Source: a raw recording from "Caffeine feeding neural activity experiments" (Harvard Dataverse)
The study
Five starved, tethered female Drosophila were imaged in 4-min trials before, during and after drinking sucrose alone (one fly) or sucrose with 8 mg/ml (one) or 40 mg/ml caffeine (three), to follow neural activity and behaviour. Controls are pre-feeding trials and the sucrose-only fly; trials of one fly are repeated measures.

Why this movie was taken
It is one post-feeding trial of high-caffeine fly 2, starting 23.6 min after the start of the trial in which it was fed 40 mg/ml caffeine + 8 mg/ml sucrose. All neurons express GCaMP6f and tdTomato. Top left: two-photon cross-section of the cervical connective, dorsal up (inferred), 0.48 µm/px across; green GCaMP6f (calcium), magenta tdTomato (anatomy), not motion-corrected. Axons appear as ellipses; the paired giant fibres lie at the dorsal midline. Top right: motion-corrected GCaMP dF/F, black 0 or less, blue 40%, red 100%, orange 200%, yellow 300%, white 400% or more; F0 is from this trial's dim frames, and residual motion can mimic signal. Bottom: side camera, head right, fly on an air-supported ball; time-averaged, so steps are not resolved. 243 frames, 0.986 s each (16 scans averaged), 0-239.5 s.

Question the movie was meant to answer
What, if anything, happens to calcium signals across the connective during this trial, where and when, and how does it relate to the fly's visible behaviour?

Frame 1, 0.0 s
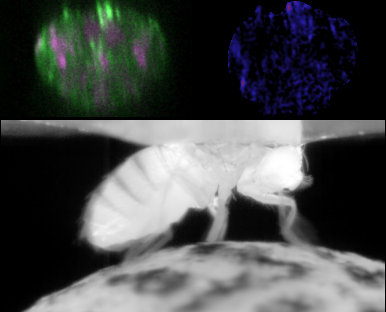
The cervical connective is the fly's "neck" nerve, cut here in cross-section. Axons descending from the brain carry commands for walking, posture and escape to the leg and wing circuits, while ascending axons return information about the body's state. All neurons express the reporters, so GCaMP6f reports calcium entering axons as they fire, or released from internal stores, and tdTomato marks where axons lie. The two broad tdTomato-rich, GCaMP-poor profiles beside the dorsal midline are probably the giant fibres, which drive escape take-off and are normally silent.

The trial asks whether a large caffeine dose, absorbed over more than 20 minutes, disturbs this traffic. From other work, caffeine blocks adenosine receptors in mammals, inhibits phosphodiesterases and, at high concentrations, opens ryanodine receptors that release calcium from the endoplasmic reticulum.

At the start the connective is near baseline: dF/F is at or below about 40% almost everywhere, with slight elevation at the dorsal midline and one lateral edge, where residual motion could contribute. The fly stands on the ball with its abdomen swollen and pale, consistent with a full crop. Blurred foreleg and hindleg tips show that some legs moved during the averaging, but the sharp ball pattern argues against brisk walking.

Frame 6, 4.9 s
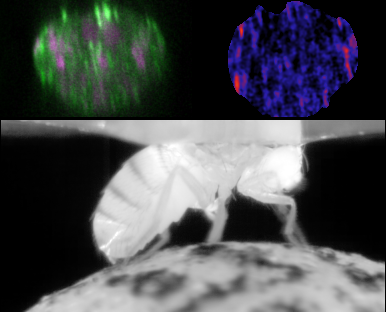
The fly bends its abdomen down first, and calcium rises in the connective only afterwards, as the fly draws in its mouthparts. Between 0 and 3 s the abdomen flexes ventrally until its tip meets the ball and the near hindleg refolds, yet most axons stay near their starting level. The bend was therefore probably driven mainly by motor circuits in the ventral nerve cord, or by descending axons too few or too weakly active to detect here.

At 4.0 s the mouthparts, whose bristly tip had shown in front of the head from the start, pull back. A weak rise then spreads through much of the cross-section, midline included, and by 4.9 s bundles at both lateral edges reach about 100-200% dF/F. These may be axons that command or report the mouthpart movement, or the foreleg movement still blurring the leg tips. Over the whole nerve GCaMP6f brightens about 20% and tdTomato about 5%, so calcium probably rises, but the nerve also shifts by roughly half a micrometre, so motion may add to the edge signal. The presumed giant fibres show no distinct rise, and the ball only rocks, so neither escape nor sustained walking is evident. Caffeine's role cannot be judged from this.

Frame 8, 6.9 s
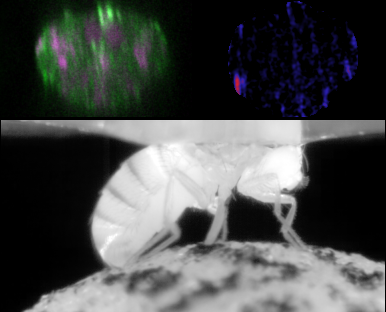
The connective's brief activation dies away as the mouthparts partly re-emerge and the legs come to rest, while the abdomen stays bent. By 5.9 s calcium has fallen through most of the cross-section, and by 6.9 s it is back near baseline. Over the same 2 s the blurred foreleg sharpens into a still stance and the abdomen tip stays on the ball. The axons therefore follow the mouthpart withdrawal or the leg adjustment better than the held abdominal posture, which weakens the idea that they tonically report abdominal position, though a brief signal at the change of posture remains possible.

GCaMP6f signals typically decay within about a second, so the firing probably stopped around 5 s. The nerve slides back and tdTomato dims by a few percent as the signal falls, so part of the drop, especially at the edges, may be motion, but GCaMP6f falls much more than tdTomato.

One ventrolateral bundle stays at about 100% or more. It may contain axons still firing, but its position at the nerve's edge leaves residual motion possible. The quick recovery elsewhere shows that this rise was transient; a constant caffeine-raised level would be hidden, because F0 comes from this trial.

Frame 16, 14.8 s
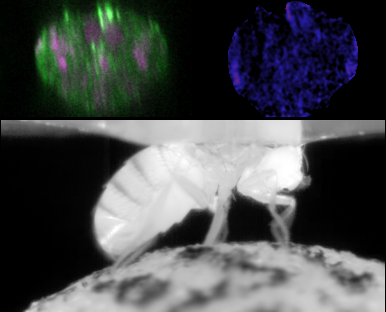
The connective stays quiet through most of this interval while the fly repeatedly shifts its abdomen and hindlegs, then shows a weak, diffuse rise at 14.8 s. The ventrolateral bundle stays elevated at 7.9 s but fades by 9.9 s, so its signal was transient. It lasted longer than GCaMP6f decay after a single burst would predict, suggesting continued firing unless residual motion created it.

The abdomen lifts off the ball between 10.9 and 13.9 s with little calcium change, again consistent with mainly local control in the ventral nerve cord. By 14.8 s it has lowered again, the near hindleg has extended and the forelegs are blurred by movement. dF/F now reaches about 40% across much of the nerve and somewhat more at its edges, though the altered motion-corrected outline makes the edge and dorsal-midline gains uncertain.

Leg blur at 7.9 and 10.9 s brought no broad rise, so leg movement alone does not detectably recruit these axons.

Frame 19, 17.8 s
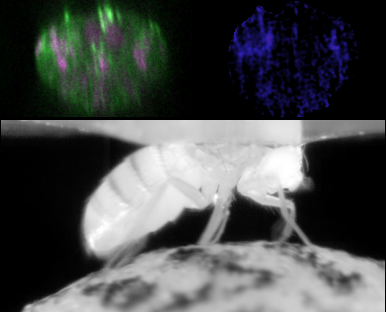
The fly shifts its stance with little connective-wide activity, and only a small dorsolateral group of axons brightens clearly at the end. The weak rise at 14.8 s has mostly faded by 15.8 s, so it was a brief event.

At 16.8 s a foreleg swings forward, the hindlegs move and the abdomen extends off the ball, while most axons stay below about 40% dF/F. By 17.8 s the foreleg is planted ahead of the head, the abdomen is still raised and the ball has turned only slightly, which looks more like a postural adjustment than sustained walking. A dorsolateral bundle on one side then reaches about 40%, with a fainter streak opposite. Because this accompanies both the foreleg swing and the abdominal lift, it may be ascending feedback about either, or descending drive for the next movement; one frame cannot separate these, and residual motion remains possible. The presumed giant fibres stay dark. So far, no sustained, nerve-wide calcium elevation has developed within this trial.

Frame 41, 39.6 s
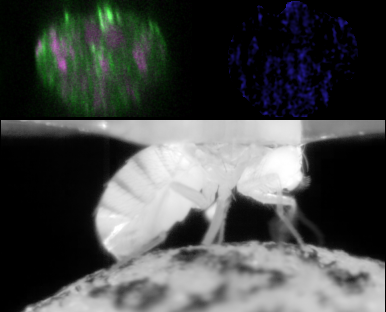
The connective stays near baseline for about 20 s while the fly keeps changing posture. The dorsolateral signal of 17.8 s is gone by 21.8 s, and what remains is scattered, mostly under 40% dF/F; the dorsal-midline patch at 39.6 s accompanies a changed correction outline, so it may be motion. The abdomen flexes onto the ball by 24.7 s, lifts by 28.7 s, is raised again at about 33 and 37 s, and is down at 39.6 s, while the hindlegs shift and a foreleg blurs. The ball rocks back and forth with little net turn.

These bends and lifts pass without the strong lateral activation of 4.9 s, which supports mainly local control in the ventral nerve cord, although bursts too weak or sparse for this imaging could be missed. The repeated bending may reflect gut or crop distension or restlessness, but nothing here separates these or implicates caffeine. Because F0 comes from this trial, a constant caffeine-raised calcium level would be hidden; only slow rises within the trial can be excluded.

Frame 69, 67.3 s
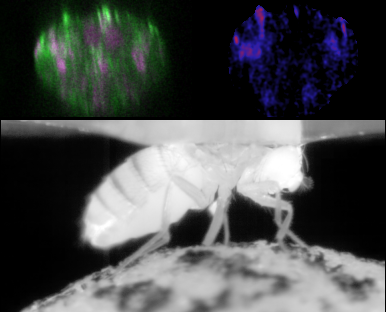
A set of axons on both sides of the connective becomes active at 66-67 s as the fly lifts its abdomen; earlier signals in this interval are weaker or confined to the nerve's edge. The mouthparts draw in at 40.6 s, with a faint rise that includes the midline, and again at 46.5-47.5 s, when spots at the lateral edges exceed 100% dF/F and persist to about 50 s. The nerve shifts by about a micrometre at 47.5 s and tdTomato dims, so motion may explain much of that edge signal.

At 67.3 s lateral and dorsolateral bundles reach about 40-100%, more strongly on one side, and two ventral groups rise weakly on either side of the midline. This paired layout, with GCaMP6f also brighter in the uncorrected image, favours real firing over motion, although the dorsolateral streaks lie at the nerve's edge.

The rise begins by 66.3 s, while the abdomen is lifting and the legs take new positions. The lifts near 48.5 and 55 s brought no comparable dorsolateral activity, so lifting alone is not enough, and these axons may carry descending drive or ascending feedback for a wider adjustment. The presumed giant fibres stay dark, and the ball barely turns.

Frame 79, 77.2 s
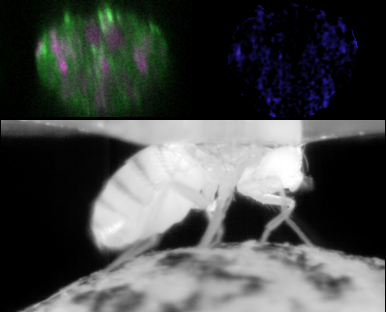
The lateral axon activation ends within 2 s, and the fly then bends its abdomen and shifts its legs with little detectable traffic in the connective. By 69.3 s the bundles active at 67.3 s are back near baseline. Their signal was thus a brief event around the postural change, not the start of a lasting rise.

The abdomen is already flexing at 69.3 s, holds its tip on the ball at 70.3 and 72.2 s, and has lifted by 74.2 s, while dF/F stays mostly below 40%. This quiet bend-and-lift cycle again fits mainly local control in the ventral nerve cord.

At 75.2 s the ball blurs as it turns, and by 77.2 s the forelegs are splayed in a new stance, probably after a few steps. Only a weak diffuse rise and one small lateral spot near 40% or slightly more accompany this. The spot may be leg-related axons, but it sits at the nerve's edge, where motion can mimic signal. The drive for this small movement was evidently too sparse or weak to resolve here. The presumed giant fibres remain dark.

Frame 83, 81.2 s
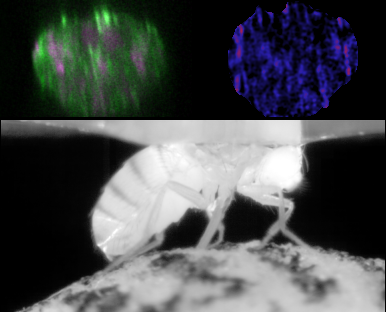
A weak activation spreads through the connective at 81.2 s as the fly draws in its mouthparts, after three seconds in which it bent and held its abdomen with little axonal calcium change. The tip is back on the ball by 78.2 s and stays there, another quiet bend that fits local control in the ventral nerve cord. The small lateral spot persists through 79.2 s and fades by 80.2 s while the legs are nearly still, so my suggestion that it reflects leg-related axons looks less likely.

At 81.2 s bundles along both lateral edges reach about 40-100% dF/F, with a fainter rise between them that includes the midline. The bristly mouthpart tip blurs and pulls back against the head, while the antenna keeps its place and the forelegs change position slightly. The mouthparts also withdrew at 4 s, when a similar rise began, so these axons may carry commands or feedback for feeding-related movement. The nerve shifts by more than a micrometre over these two seconds, so motion may contribute, especially at the edges; however, GCaMP6f summed over the whole nerve rises by about 16% with tdTomato unchanged, which favours some real calcium increase. The presumed giant fibres show no distinct rise, and the ball barely turns.

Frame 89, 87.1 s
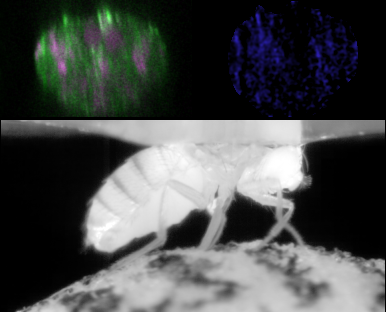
A set of dorsolateral axons activates for about two seconds while the fly holds its abdomen raised and moves its legs, then falls silent as the legs settle. The lateral signals of 81.2 s persist at 82.1 s, and by 83.1 s most have faded as the abdomen lifts; one ventrolateral bundle still at about 100% sits at the nerve's edge, where motion can mimic calcium. Hindleg and foreleg movement follows at 84-86 s. At 85.1 s a dorsolateral patch reaches about 100% dF/F, with a weaker counterpart opposite. It extends well inside the nerve, so real firing is more likely than motion. These axons may carry leg commands or leg feedback, or follow the abdominal lift at a delay.

The mouthparts re-emerge from about 82 s to the position they held before the withdrawal, and stay there at 87.1 s with the connective near baseline; holding them out needs no sustained traffic here, consistent with control by motor neurons in the brain. The presumed giant fibres stay dark and the ball barely turns.

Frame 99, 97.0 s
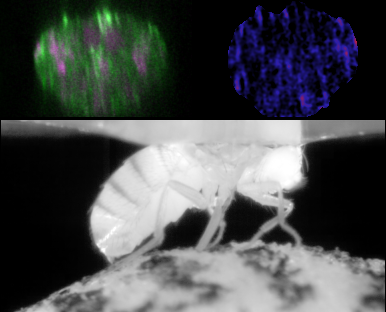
The connective stays quiet for about 8 s while the fly bends its abdomen and holds its mouthparts out, then many axons rise weakly as the mouthparts withdraw. The abdomen lowers after 90 s and its tip rests on the ball by 92.0 s, another quiet bend. The forelegs also shift at 90-94 s without detectable axonal recruitment, again showing that leg movement alone is not enough.

The mouthparts begin to blur at 95.0 s and are largely withdrawn by 97.0 s. Calcium then reaches about 40% dF/F across much of the nerve, midline included, with small spots nearer 100% ventrally and at both lateral edges. The rises at 4 and 81 s also came with withdrawal, so these axons may respond to drawing the mouthparts in rather than to holding them out. In other flies, some ascending neurons become active during trains of proboscis extension (PMC10076225), so such traffic is plausible. Mouthpart muscles may also tug the brain and neck, but the nerve shifts little here and whole-nerve GCaMP6f rises about 13% with tdTomato nearly steady, which favours real calcium; the hindleg and abdomen also shift slightly. The presumed giant fibres show no distinct rise, and the ball barely turns.

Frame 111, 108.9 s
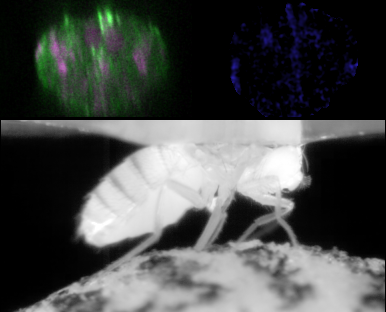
A broader, longer activation runs through the lateral connective as the fly pushes its mouthparts back out and lifts its abdomen. The weak rise at 97.0 s has faded by 99.0 s, when the mouthpart tip is just reappearing. By 100.9 s the mouthparts are blurred and further out, and calcium has risen on both sides before the abdomen lifts at about 103 s. Activity is present at each sampled moment through 106.9 s, when paired dorsolateral spots reach about 100% dF/F. The paired pattern inside the nerve, beside a dark dorsal midline that includes the presumed giant fibres, favours firing over motion.

By 108.9 s the axons are near baseline, although the mouthparts are still out, the abdomen raised and a foreleg blurred. None of these alone therefore explains the signal. Around 81-85 s the fly ran through the same sequence: withdrawal on a bent abdomen with a diffuse rise, then re-emergence and a lift followed by dorsolateral activity. These axons may help coordinate such a change of body state, or report it. "Mainly local control" thus fits the quiet bends better than every lift. The ball barely turns.

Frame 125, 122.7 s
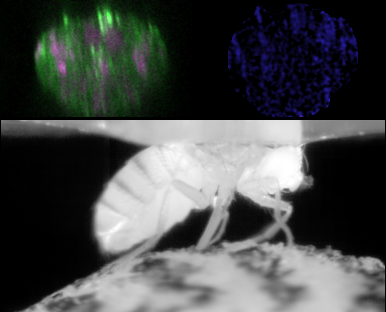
The connective falls back to little detectable traffic while the fly bends its abdomen again, with only a weak dorsolateral activation near 118 s. The abdomen lowers from 108.9 s and is strongly flexed by 113.8 s, its tip close to the ball at 115.8 s. dF/F stays below about 40%, another bend that fits mainly local control in the ventral nerve cord.

At 117.8 s, as the abdomen partly re-extends, a dorsolateral group on one side reaches about 40%, with a fainter counterpart opposite. It is gone by 120.7 s, although the abdomen is still partly raised. This resembles a smaller version of the activity around earlier lifts, so these axons may report or help start the change rather than hold the posture.

The faint diffuse rises at 113.8 and 122.7 s coincide with slight proboscis blur, so head or brain motion may contribute. Forelegs blur strongly at 115.8 and 120.7 s without clear recruitment. The presumed giant fibres stay dark, and the ball barely turns.

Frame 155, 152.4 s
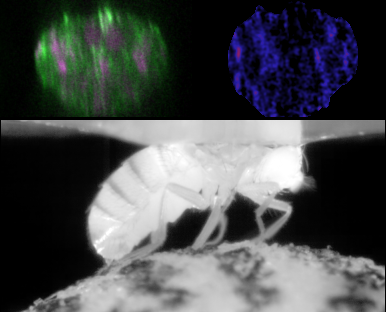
The connective alternates between brief activations around changes of posture and near-silence when the fly holds still. The abdomen tip is on the ball by 124.7 s with little signal. Only at 125.7-126.7 s, as the mouthparts draw in, does a diffuse rise appear that includes the midline, with narrow bundles at both lateral edges reaching about 100% dF/F and lingering at 127.7 s. The rise thus follows the mouthparts rather than the bend. The nerve shifts by about a micrometre, so the edges may be partly motion, although whole-nerve GCaMP6f rises 18% with tdTomato steady. This has faded by 128.7 s.

The abdomen lifts off the ball at about 133.6 s, but the paired dorsolateral rise comes at 136.6-137.6 s, approaching 100% on one side, when the mouthparts are at their furthest out. It therefore accompanies the raised, extended posture rather than lift onset. A second paired rise at 140.5-141.5 s comes as the abdomen drops, so these axons are not tied to lifting alone. Calcium falls by 142.5 s and almost vanishes at 147.5 s, with the abdomen flexed.

At 149.4 s the mouthparts withdraw again and by 150.4 s edge spots exceed 100%. At 152.4 s they re-emerge, the legs take a new stance, the ball has turned slightly, and bundles on both sides reach about 40-100%. The presumed giant fibres stay dark. The trough at 147.5 s argues against a sustained rise within this trial, though a constant caffeine effect would remain hidden.

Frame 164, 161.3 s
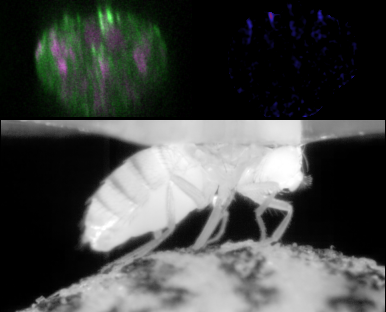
Paired dorsolateral and lateral axons fire as the fly lifts its abdomen, then fall silent while it holds the raised posture. The activity of 152.4 s continues through 153.4 s and is weaker but still present on both sides at 154.4 s, with the abdomen still flexed. At 155.4 s the abdomen blurs upward off the ball and bundles on both sides reach about 40-100% dF/F, including a patch well inside the nerve, which favours firing over motion alone. By 156.4 s the lift is complete and most of the signal has gone, so firing probably stopped about when the movement did.

This is the clearest case yet for axons that peak at the change of posture rather than its maintenance: legs and ball barely move. Activity during the three seconds before the lift cannot be feedback from it, which leaves room for descending drive, but the mouthparts and legs had also just moved, and at the peak itself command and feedback fall within the same 1 s frame.

By 161.3 s only small dorsal spots remain, one near 100% at the rim, where motion may contribute. The presumed giant fibres stay dark, and this second deep trough again shows no accumulating calcium rise.

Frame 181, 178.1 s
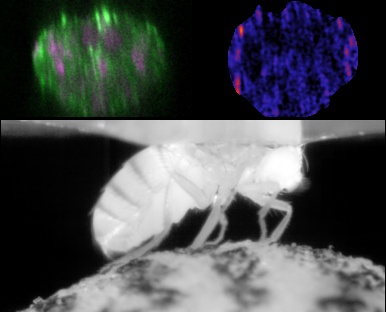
The connective passes from silence to two different patterns of activity. The abdomen is still raised at 167.3 s and its tip is near the ball by 170.2 s, with dF/F below about 40%: another quiet bend. A faint lateral rise at 172.2 s has faded again by the time the lift begins at 174.2 s. At 175.2 s, as the abdomen completes its lift and blurs, a dorsolateral patch inside the nerve exceeds 40%, with a weaker counterpart opposite. This resembles the pattern at 155.4 s, but here it starts after lift onset, which leans toward feedback or a late command; a foreleg is also blurred.

From 177.2 s the mouthparts draw in, and by 178.1 s the abdomen is lower again. Bundles at both lateral edges now reach about 100-200% dF/F over a weak rise that includes the midline, resembling 81.2 and 97.0 s, which were also withdrawals. The nerve shifts by about a micrometre, so motion may supply part of the edge signal, but whole-nerve GCaMP6f rises about 20% while tdTomato changes by only about 2%. The presumed giant fibres show no distinct rise, and the ball barely turns.

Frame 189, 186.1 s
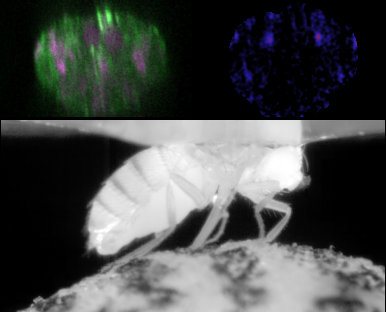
The paired dorsolateral axons fire again around an abdominal lift, beginning before it and peaking once the abdomen is up. The edge signals of 178.1 s persist at 179.1 s as the mouthparts re-emerge, and dip at 180.1 s. By 181.1 s patches inside the nerve reach about 100% dF/F on both sides while the abdomen tip is still on the ball, but a hindleg has also shifted. Activity eases at 182.1 s and returns at 183.1 s as the abdomen lifts. The early phase modestly favours descending drive over purely lift-evoked feedback, although the leg movement could explain it.

The response peaks at 184.1 s, with the abdomen raised: dorsolateral patches on both sides reach about 150-200%, and whole-nerve GCaMP6f rises by about a quarter with tdTomato unchanged and the nerve still, so this is real calcium. At 185.1 s activity narrows to two matched spots about 12 µm to either side of the midline, just lateral to the presumed giant fibres and somewhat above 100%, in the same place as the pair at 106.9 s. They still stand out weakly at 186.1 s as the rest falls quiet, suggesting later firing or slower calcium decay in these axons. The presumed giant fibres stay dark and the ball barely turns.

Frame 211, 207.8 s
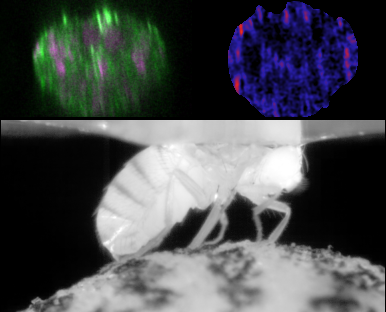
The connective falls into one of the trial's longer quiet stretches while the fly changes its abdominal posture, then rises broadly as the mouthparts draw in. The two dorsolateral spots are gone by 190.0 s, with the abdomen still raised, so those axons do not need to fire to hold the posture. The abdomen sags partly at 193-197 s, lifts again at 197.9 s, and then drops onto the ball at 206-207 s. dF/F stays below about 40% through 205.9 s, so both the lift and the drop pass without detectable dorsolateral traffic. This fits local control in the ventral nerve cord, and relaxation of the muscles that held the abdomen up could account for the lowering.

The mouthparts stay out through 203.9 s without sustained activity, and by 207.8 s they have drawn in. Calcium now rises weakly across much of the nerve, starting at the midline at 206.8 s and reaching about 100-200% at both lateral edges. This repeats 81.2, 97.0 and 178.1 s, strengthening the link to mouthpart withdrawal. The edges could partly reflect neck motion, but whole-nerve GCaMP6f rises about 20% with tdTomato up only 2%. The presumed giant fibres show no distinct rise, and the ball barely turns.

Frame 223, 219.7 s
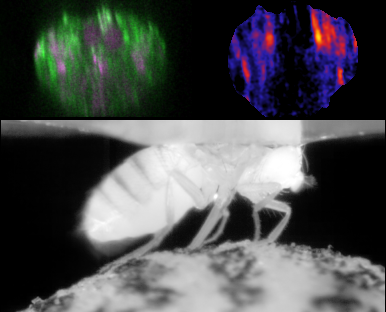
The paired dorsolateral axons fire through a staged abdominal lift and reach their strongest response in the notes so far. The diffuse rise peaks at the lateral edges at 208.8 s and falls back by 209.8 s; lateral activity has built up again by 211.8 s with the abdomen tip still at the ball. As the lift begins at 213.8 s, a dorsolateral group on one side exceeds 100% dF/F; by 215.7 s its counterpart opposite dominates. The nerve does not shift sideways between these frames, so the two sides can probably be driven separately.

Activity persists at 217.7 s with the abdomen raised and nearly still, so these axons can also fire during a held lift. At 218.7 s the abdomen rises a little further and the mouthparts reach their fullest extension, and at 218.7-219.7 s calcium reaches about 200-300% on one side and 150-200% on the other. A faint ghost beneath the abdomen at 219.7 s shows that it starts to drop within that frame. The forelegs and ball barely move, which ties the signal to the abdomen or mouthparts, as command or feedback. Whole-nerve GCaMP6f rises about a quarter with tdTomato up only 1-3%, so this is real calcium. The dark midline, including the presumed giant fibres, points to selective firing rather than nerve-wide, caffeine-driven calcium release.

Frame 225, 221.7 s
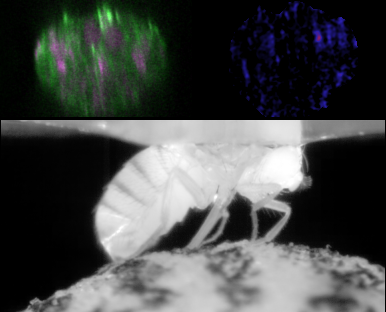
The dorsolateral axons stop firing as the abdomen drops and the mouthparts pull back from full extension, so they appear to favour the raised, extended state over a bend. By 220.7 s the abdomen has dropped most of the way and the strong 200-300% dF/F response has collapsed to two matched dorsolateral spots, near 100-150% on the stronger side, plus weak lateral bundles. By 221.7 s the tip is on the ball and only one small spot remains above 40%.

A fall over 1-2 s fits GCaMP6f decay after firing ends, with brief residual firing possible in the paired spots. The GCaMP drop in the uncorrected image is far larger than the few-percent dip in tdTomato and the half-micrometre shift, which makes lost focus unlikely as the main cause. Losing a descending lift command could let the abdomen fall, but lift-specific feedback would also go quiet, and the mouthpart movement remains a confound.

Such rapid recovery after the strongest response noted gives no sign that caffeine is prolonging calcium signals here, though no control is shown. The presumed giant fibres stay dark.

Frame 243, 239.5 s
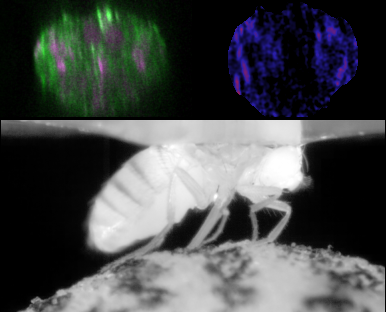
The connective stays almost silent while the abdomen is held up, then re-activates in several short episodes as the fly lowers and lifts it again. The abdomen has left the ball by 224.7 s, yet dF/F is near its lowest through 226.6 s and, apart from a weak rise at 228-229 s, stays mostly below 40% through 230.6 s. That lift brought no dorsolateral burst, and holding the posture needs no sustained activity in these axons.

At 231.6-232.6 s paired dorsolateral bundles reach about 40-100% as the abdomen sinks, so lowering can also accompany this pattern. It returns at 235.5 s with a small lift. At 236.5-237.5 s the mouthparts draw in, a diffuse rise includes the midline, and edge bundles reach about 100-150%; the nerve shifts sideways, so motion may add to the edges. At 239.5 s the abdomen is blurred and the signal has sorted into paired lateral and dorsolateral bundles at about 40-100%, beside a dark midline, with legs and ball still.

Across the trial, activity comes in brief, mostly bilateral episodes around abdominal and mouthpart movements, without giant-fibre recruitment or lasting calcium build-up. Whether caffeine shaped this needs the pre-feeding and sucrose-only trials.

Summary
The cervical connective carries commands from brain to body and returns reports on body state. Throughout this trial its axons stayed mostly quiet (dF/F at or below about 40%), broken by brief episodes of two kinds. In the first, a weak rise including the midline began as the mouthparts drew in, usually with the abdomen flexed on the ball, and the lateral edges then brightened as the nerve shifted (4-5, 81-82, 97, 126.7, 178, 207.8 and 237 s; faint at 40.6 s, mainly at the edges at 47.5 and 150 s). In the second, paired dorsolateral axons fired beside a dark midline: at 67.3, 85, 102-107, 137.6, 155.4, 175.2, 181-185, 212-220 and 231-239 s. The strongest response, 200-300% at 218.7-219.7 s, came with the abdomen raised and the mouthparts fully out, and collapsed within two seconds as the abdomen dropped. Many bends, about two thirds of the lifts, and most held postures showed little dorsolateral traffic, probably because they are controlled largely within the ventral nerve cord. The presumed giant fibres showed no distinct rise. The fly shifted its legs, took perhaps a few steps near 75 s, and otherwise barely turned the ball.

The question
The movie answers this partly. Calcium rises briefly and recurrently during changes of mouthpart and abdominal posture. In most diffuse episodes, as at 97.0 and 178.1 s, whole-nerve GCaMP6f rises 13-22% while tdTomato changes by about 2% or less, favouring real calcium, although the edges shift by up to about a micrometre. Dorsolateral episodes are selective. Activity grew more frequent late in the trial, but the troughs stayed equally deep (33, 147.5, 204.9 s), so there was no build-up. One-second averaging cannot separate command from feedback, and F0 from this trial hides a constant elevation. Whole-nerve transients of similar size occur in a sucrose-only fly and an unfed fly, both of which walked much more, so caffeine is not needed for transients this large. Caffeine's effect needs this fly's own pre-feeding trial.

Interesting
1. Mouthpart withdrawal predicts the diffuse rise: over nine withdrawals, midline dF/F tripled in the frame of withdrawal (about 5% to 15%). A lift with dorsolateral activity often followed several seconds later. Confidence: moderate to high for timing, moderate for a neural origin. Test: repeat with a calcium-insensitive green reporter, and drive proboscis motor neurons optogenetically.

2. Dorsolateral axons are only loosely tied to lifting. Nine of 27 measured lifts had a clear response, not reliably more than chance alignment, and paired rises also came during lowering (141 and 232 s). Full mouthpart extension may matter as much. Confidence: low for a lift command. Test: image sparse descending and ascending lines at higher speed, then silence or activate them.

3. Matched spots about 12 µm either side of the midline recur in the same place (106.9, 184-186 and 213-221 s) and stay dark in the diffuse rises, so they could be one identifiable axon pair; the stronger side switched between 213.8 and 215.7 s. Confidence: moderate. Test: trace these axons by sparse labelling and measure both sides in registered frames.

